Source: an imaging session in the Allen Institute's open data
# One flash late: somatostatin interneurons in the visual cortex of a mouse that works, then quits

When a repeatedly flashed picture is swapped for another, a trained mouse can report the swap in about 0.4 seconds. Most of the somatostatin (Sst) interneurons recorded here took longer. As a group they answered the first flash of the new picture no more strongly than the last flash of the old one. Their response jumped only on the second flash, by about three quarters, when the mouse had already made its choice.

That could have been an echo of licking and reward, but this mouse supplied its own control. It stopped working 37 minutes into the task and sat through another 23 minutes of pictures. The late jump survived. Then a short film came on, and its best moments drove the same cells to about ten times their average response to their best picture. Among them sat two cells that did nearly everything in reverse.

## The cells and the experiment

Sst cells are inhibitory neurons that mainly contact the dendrites of pyramidal cells. Other work has shown that in the upper layers they pool excitation from many neighbouring pyramidal cells, through synapses that start weak and strengthen with repeated use. They are in turn inhibited by interneurons containing vasoactive intestinal peptide (VIP). This wiring suits them to restraining activity that is widespread and prolonged (reviewed by Yavorska and Wehr, 2016, Frontiers in Neural Circuits).

The recording comes from one seven-month-old female mouse in the Allen Institute's Visual Behavior project. A two-photon microscope followed the calcium indicator GCaMP6f in 43 labelled cells, about 11 times a second. Twenty-four lay in primary visual cortex (V1), at depths of 150 and 225 micrometres. Nineteen lay in the neighbouring lateromedial area (LM), at 75, 225 and 300 micrometres. Responses below are percentage rises in fluorescence, an indirect measure of firing.

One of eight natural pictures flashed for 250 milliseconds every 750 milliseconds, and the mouse earned water by licking when the picture changed. Occasionally a flash was left out. The pictures were thoroughly familiar from 69 earlier sessions, so a "new" picture here means only one that differs from the last. Five minutes of grey screen came before and after the hour-long task, and ten repeats of a 30-second film ended the session.

While it worked, the mouse was impulsive, starting a bout of licks about every four seconds. It caught 45 of 68 changes (66%), against a 32% chance of licking at an unchanged flash after a similar wait. After quitting it caught none of 141 and hardly moved the running wheel.

Flashes excited 37 of the 43 cells, 20 in V1 and 17 in LM, with signals beginning to rise about 50 milliseconds after the picture appeared. These are the flash-driven cells. Three others were more active between flashes than during them, and three had no consistent overall response.

## A typical flash uses a small part of the cells' range

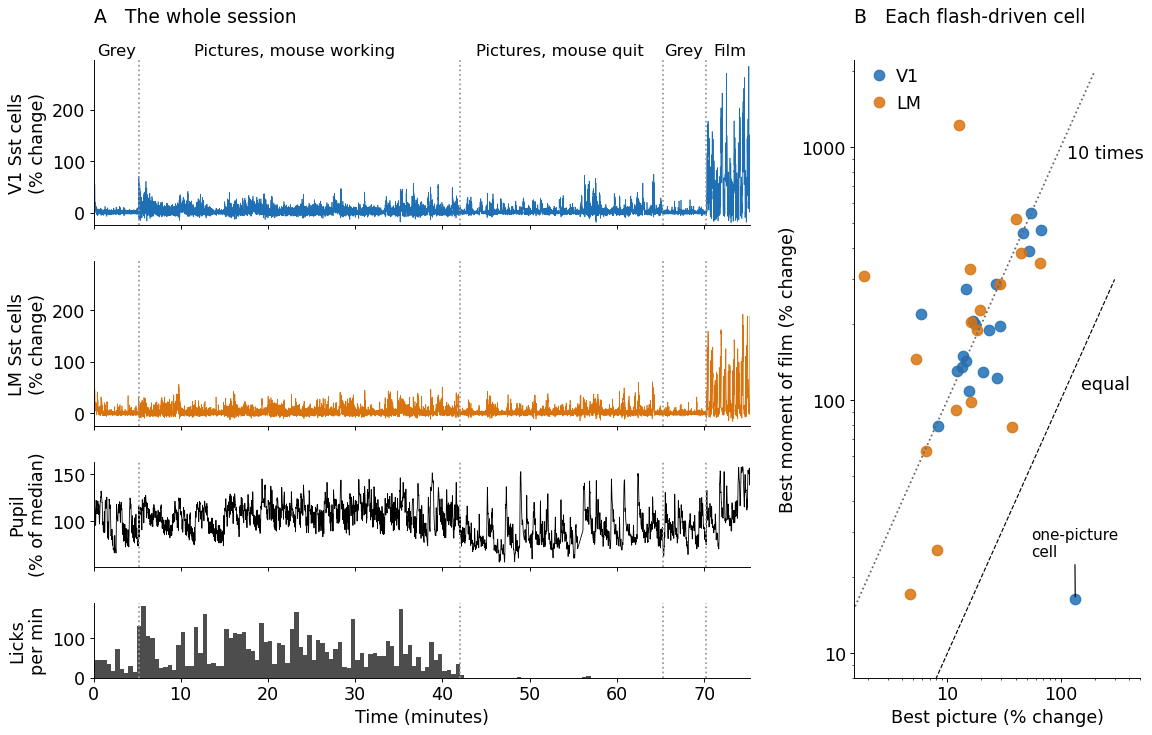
Averaged over showings, the typical flash-driven cell brightened by 17% for its best picture and by 196% at its best moment in the film, a median factor of about ten (panel B). The film clearly won in 34 of the 37 cells, and the other three hardly responded to it. Different cells peaked at different moments, and each tended to repeat its own pattern, with a median correlation of 0.53 between single showings. The task did occasionally drive the cells hard: a typical cell's largest single signal in the film was only about twice its largest in the hour of pictures.

Part of the tenfold gap is built into the comparison, because calcium accumulates during a continuous stimulus and a film offers many more scenes to choose from. Yet over an interval as brief as a flash response, the film's best rise was still 3.8 times the picture's. It was 2.4 times larger even than the responses of the working mouse to freshly changed pictures. Arousal probably also contributed, since the showings with the widest pupil drew the largest responses. But the advantage in peak height remained sevenfold in showings during which the mouse sat still.

The known wiring offers a likely explanation. A moving scene keeps many pyramidal cells firing for seconds, which is what strengthening synapses need, whereas a quarter-second flash ends almost as recruitment begins. This session cannot separate the effects of motion, duration and familiarity. It does show that a cell that looks feeble during the task may be far from its ceiling.

## Most Sst cells answer a change on the second flash

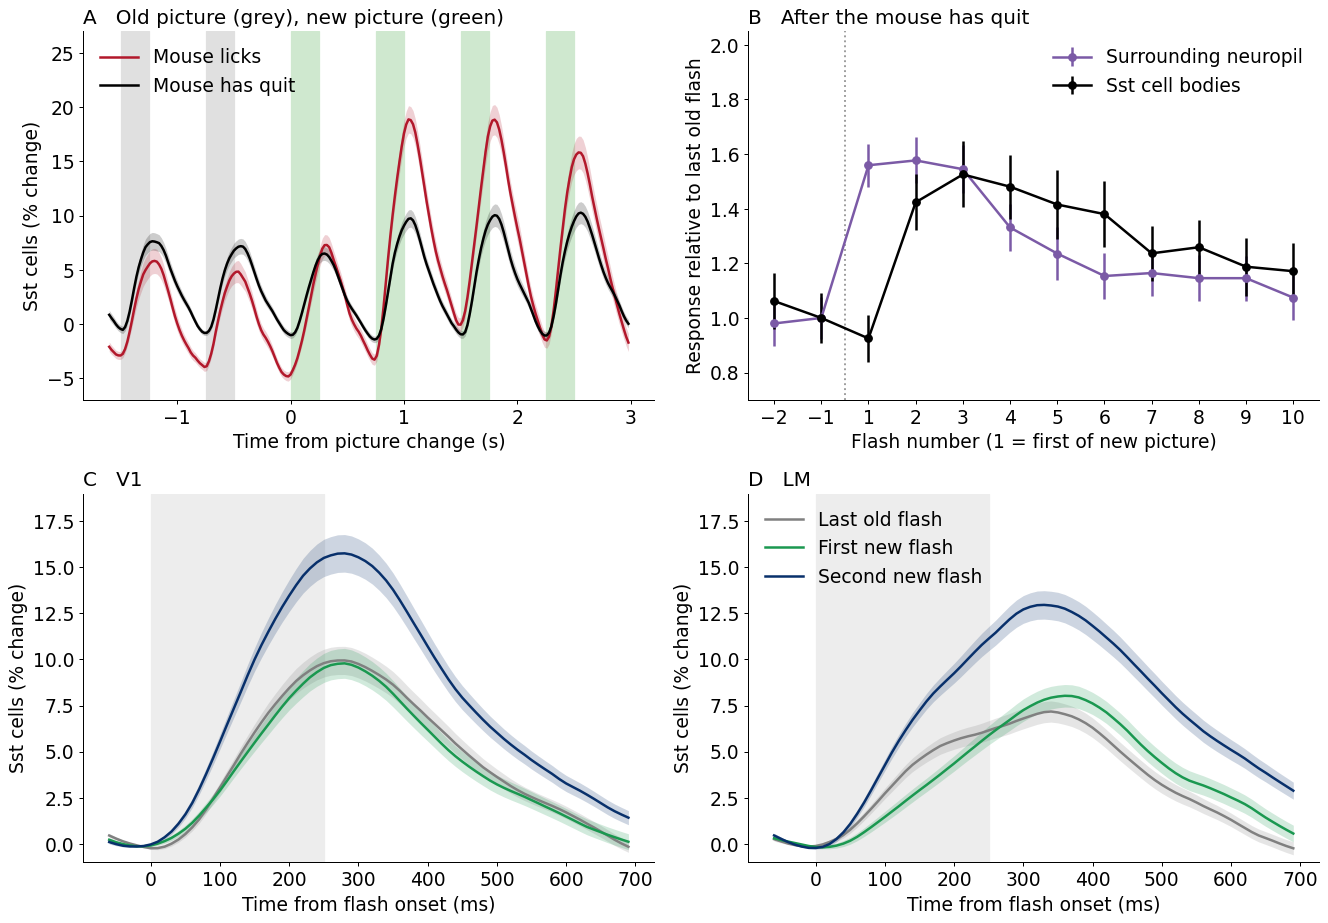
Across 206 picture changes, the flash-driven cells' response to the first new flash was 0.96 times their response to the last old one. The second new flash drew 1.77 times as much as the first (95% interval 1.58 to 2.00). The increase appeared in 32 of the 37 cells and was individually reliable in 20, while no flash-driven cell reliably fell. It held for all eight pictures and in both areas.

The flat average on the first flash hides some disagreement, since seven cells reliably rose and six fell. The six shallowest LM cells, at 75 micrometres, were as a group on time. Their small response more than doubled on the first new flash and showed no reliable further gain on the second.

Reward was not required for the late jump (panel A). The ratio of second to first flash was 1.9 when the mouse licked and drank, 2.1 when it missed the change, and 1.6 after it had quit. Licking brought a boost of its own. On caught changes the first new flash already drew 1.3 times the previous response, but so did an unchanged flash at which the mouse licked by mistake, and the flash after such a lick grew a further 1.4-fold.

The cleanest evidence therefore comes after quitting, when a change produced no average dilation of the pupil and no movement of the wheel. The response stayed high for a few flashes and then sagged (panel B), losing 28% by the tenth to twelfth. Two processes seem to overlap: a quick build-up that takes one flash and a slow fading that takes about ten. At a change, the population's faded response to the old picture happens to equal its unbuilt response to the new one.

The build-up appears to belong to the picture and does not simply follow the cell's own recent activity. If an Sst cell merely became more excitable after firing, an old picture that drove it well should prepare it for the new one. It did not. For new pictures that a cell favoured, the second flash beat the first by a factor of 1.7 whether the old picture had been among its best or its worst.

The neuropil, the mesh of labelled fibres around the cell bodies, behaved differently. Its response rose by 57% on the very first new flash and by only a further 8% on the second. News of the change thus reaches the tissue on time. The cell bodies' lag was not created by correcting for this background, since their uncorrected signal still grew 1.5-fold from first flash to second. The source of the neuropil signal is uncertain, however. It could reflect input arriving on Sst dendrites, or the axons of Sst cells that respond promptly, as the shallowest LM cells did.

One plausible mechanism is that each picture recruits its own set of pyramidal cells, whose synapses onto Sst cells must be primed afresh. That priming would have to outlast half a second of grey screen. Whether it survives a skipped flash is unclear, because the next rise in fluorescence was unchanged while estimated firing was about 30% lower. Another possibility is that a change briefly recruits inhibition onto Sst cells, masking a stronger input. Either could give pyramidal dendrites one flash in which inhibition has not caught up. That consequence is a guess: pyramidal cells were not recorded, and the prompt neuropil signal would argue against it if it comes from Sst axons.

Other work offers partial parallels. The effect of long familiarity on V1's evoked potentials also appears only from the second presentation of a stimulus, in a circuit where familiar stimuli recruit Sst cells (Hayden and colleagues, 2021, Journal of Neuroscience). On the other hand, during ten seconds of continuous stimulation about two thirds of V1 Sst cells weaken and only one third strengthen (Heintz and colleagues, 2022, Nature Communications). The population here did both, in sequence.

## In LM the first response is also slow

The two areas differed within that first flash (panels C and D above). In V1 the population response reached half its height at 130 to 140 milliseconds, whether the picture was old or new. In LM it did so at 130 milliseconds for the last old flash, at 190 for the first new one, and at 140 for the second. The early shoulder of the LM response shrank when the picture changed and was back one flash later.

The delay relative to the second flash was about 50 milliseconds (95% interval 30 to 70), and it persisted after the mouse quit. It is shorter than one imaging frame and emerges only over many changes. Single cells varied widely, so the contrast between areas is tentative. One guess is that LM's Sst cells depend on primed inputs for their early response, and without them must wait for local activity to build.

## Responses fall with arousal when the mouse quits

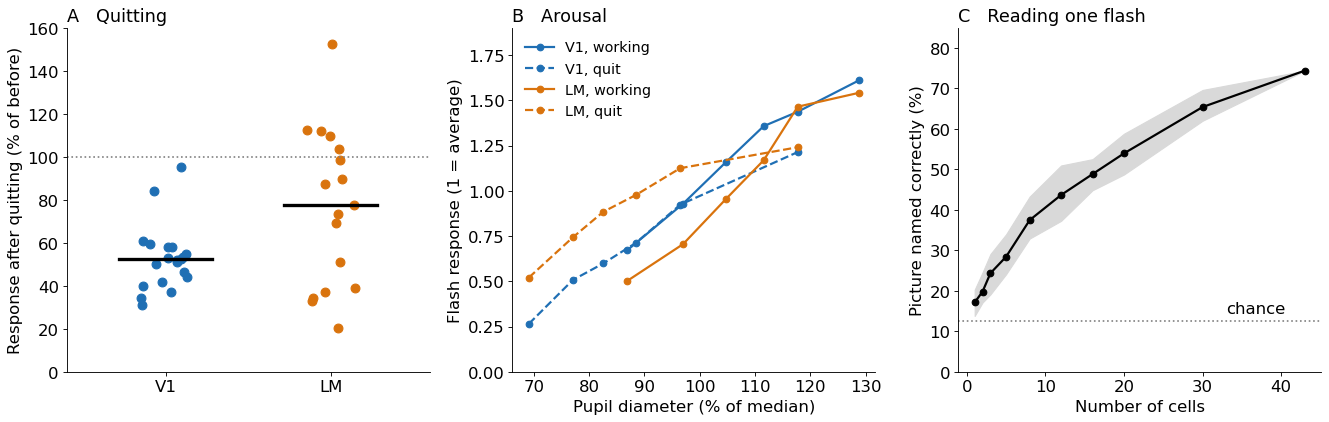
When the mouse gave up, its pupil narrowed by 21% and all 20 flash-driven V1 cells weakened. For the same pictures at a similar stage of repetition, the median V1 cell kept 52% of its earlier response (panel A). The median LM cell kept 78%, and five of the 17 grew stronger. LM cells were varied enough that this difference between areas is only suggestive.

Much of the drop was the loss of the surges that came with each bout of licking. Measured against lulls in the working period, with no lick in the two seconds before a flash or just after it, the median V1 cell kept 71% of its response and LM cells were no weaker at all. This is why the flashes just before a change, when the working mouse had to hold off licking, drew similar responses in the two periods.

Fading of the preparation is an unlikely cause. The full V1 drop was already present between the ten minutes before quitting and the ten minutes after, and the largest signals of the day came later, during the film.

The cells mostly tracked arousal (panel B). Flashes in the widest fifth of pupil sizes drew responses 2.8 times those in the narrowest fifth in V1, and about twice in LM. Without licking or wheel movement the factors were still 2.5 and 1.8. Thirty-two of the 37 cells reliably followed the pupil, and none went the other way. Pupil size accounted for more than half of the V1 drop at quitting. Licking, movement and the resting direction of gaze all changed at the same time, so this session cannot tell whether task engagement has a signal of its own.

A simple account of arousal has VIP cells switching Sst cells off. These cells did the opposite, in line with reports that running enhances Sst responses when a visual stimulus is present (Pakan and colleagues, 2016, eLife; Dipoppa and colleagues, 2018, Neuron). Probably an aroused cortex sends them more excitation than VIP cells can cancel. A wider pupil also admits more light, which this session cannot rule out as a contributor.

## Sst cells carry the identity of the picture

Pooling many inputs did not make these cells interchangeable. The median flash-driven cell responded to six of the eight pictures, but 35 of the 37 had reliable preferences among them. From a single flash, a simple readout of all 43 cells named the picture correctly 74% of the time on stretches of the session it had not been trained on. Chance is 12.5%. One randomly chosen cell gave 17%, eight gave 37%, sixteen gave 49% and thirty gave 65%, with no plateau in sight (panel C).

Accuracy fell from 79% to 68% when the mouse quit, so much of the information outlasted the animal's interest. Accuracy was also lower on the first new flash than on the second, 60% against 76%, although readouts fitted to each flash separately narrowed this to 62% against 68%. Each picture evidently calls up its own pattern of Sst activity, probably inherited from the particular pyramidal cells that feed each interneuron.

A few cells were far more selective. One V1 cell at 150 micrometres brightened by 140% for one picture and by no more than 6% for any other. It signalled 92% of that picture's 546 flashes, at a threshold crossed by 1% of other flashes, and kept responding through a run of 104 presentations (panel D below). It barely noticed the mouse quitting, and it was nearly silent throughout the film. Two of the shallowest LM cells were similarly choosy about the film, each answering one passage of a second or two on all ten showings. Such cells may be dominated by a few similarly tuned inputs.

## Two cells fill the gaps

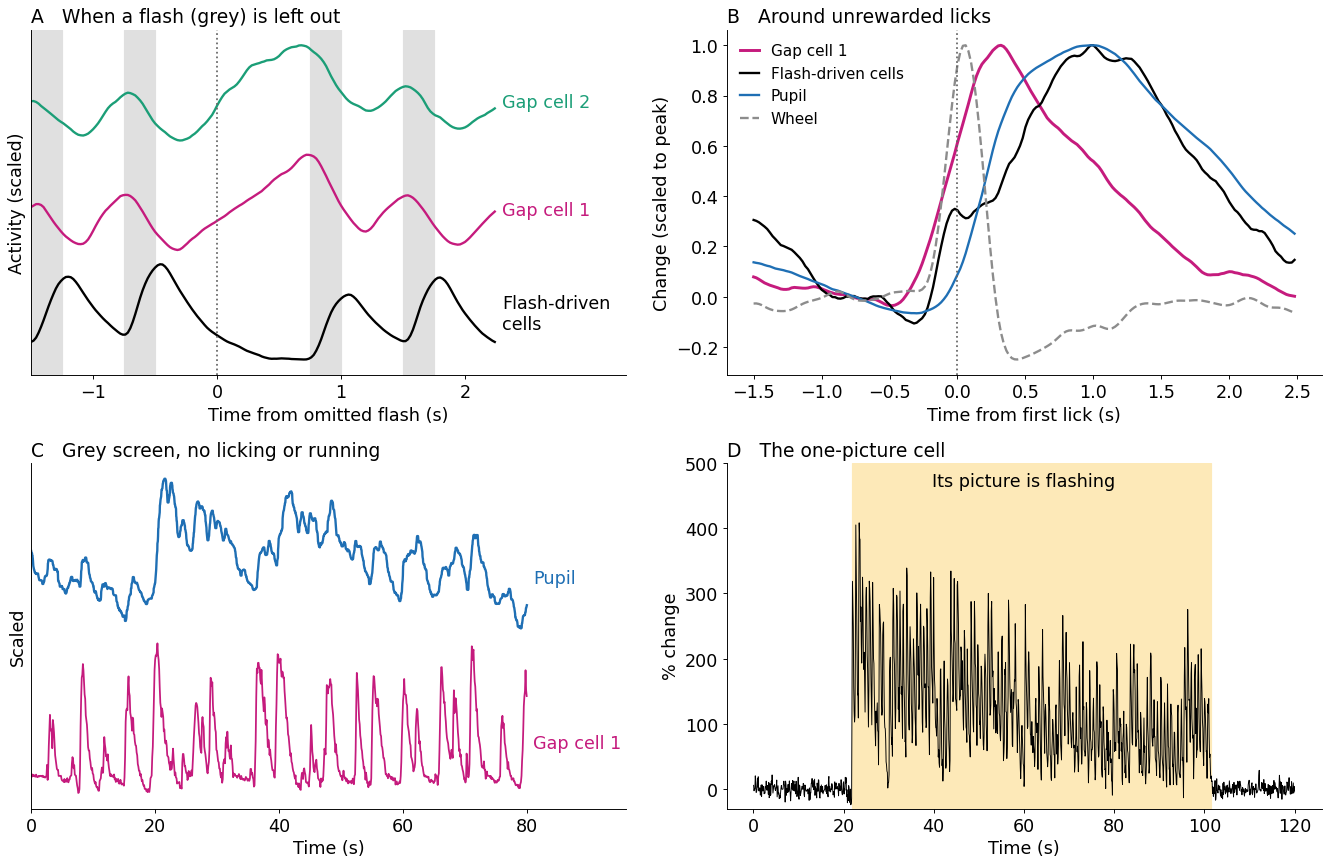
When a flash was left out, as happened 133 times, the flash-driven population simply continued to decay. Only two of the 43 cells reliably rose, both in V1, at 150 and 225 micrometres (panel A, where shaded bars mark the pictures). These gap cells climbed during the blank intervals and were cut off by each picture. When the picture failed to come, they kept climbing for roughly another 0.7 seconds, until the next one arrived. They did this equally clearly before and after the mouse quit.

The two lay close together in simultaneously imaged planes, but they do not appear to be one cell seen twice. Their activity correlated only modestly during the task (0.34), and they followed different time courses around licks.

Suppression by familiar pictures and ramping through omissions are the known signature of VIP cells in this task (Garrett and colleagues, 2020, eLife). Finding them under an Sst label is unexpected. The ramp need not be a prediction, though. Both cells were at least as active during the final five minutes of grey screen, when there was no rhythm to anticipate, as during the task. The film cut their estimated firing to about a fifth of that grey-screen level. The simplest reading is that they are spontaneously active cells which visual stimulation inhibits, perhaps through their Sst neighbours.

Their identity is open. They could be an unusual Sst subtype or wrongly labelled cells. This mouse line is known to label some fast-spiking interneurons, although only about 2 to 3% of labelled cells in upper V1 (Hu and colleagues, 2013, Frontiers in Neural Circuits).

## One gap cell stirs before the mouse licks

The shallower gap cell also marked the mouse's impulsive acts. Its signal rose on 88% of 305 isolated, unrewarded lick bouts, beginning about 0.3 seconds before the first lick (panel B). The wheel twitched at about 0.2 seconds before the lick, and the pupil began to widen at the lick itself. The flash-driven cells mostly followed: 36 of 37 were more active afterwards, peaking with the pupil about one second later.

In the last 200 milliseconds before a lick, this one cell distinguished an impending bout from a quiet moment with a score of 0.77, where 0.5 is chance and 1 is perfect. All 43 cells together managed only 0.79. The wheel did as well (0.80), so the cell revealed little that the body was not already showing. Earlier than 0.3 seconds before the lick, the population was close to chance.

The cell is not a lick command. On the final grey screen, with no licking or running, it went on bursting (panel C). The pupil widened after 94% of its 52 large bursts, compared with 46% of randomly chosen moments. Its activity correlated with the rate of dilation at 0.63, against 0.04 for the typical flash-driven cell. Rapid dilations are known to follow bursts in the cortex's noradrenergic axons (Reimer and colleagues, 2016, Nature Communications). A reasonable guess is that this cell receives such an arousal signal directly, while most of its neighbours feel it later, as stronger responses to what the mouse sees.

## What this session suggests

In this one mouse, most Sst cells were recruited by visual input that persisted or repeated, in a pattern specific to the picture and at a strength that followed arousal. A minority answered a change at once, but the summed response gave little notice of it until the decision was over. That makes most of these cells better candidates for damping what has just been seen than for announcing it. Whether their late activity helps the animal detect changes would take recordings from the pyramidal cells, and a way to make the Sst cells fire one flash early.

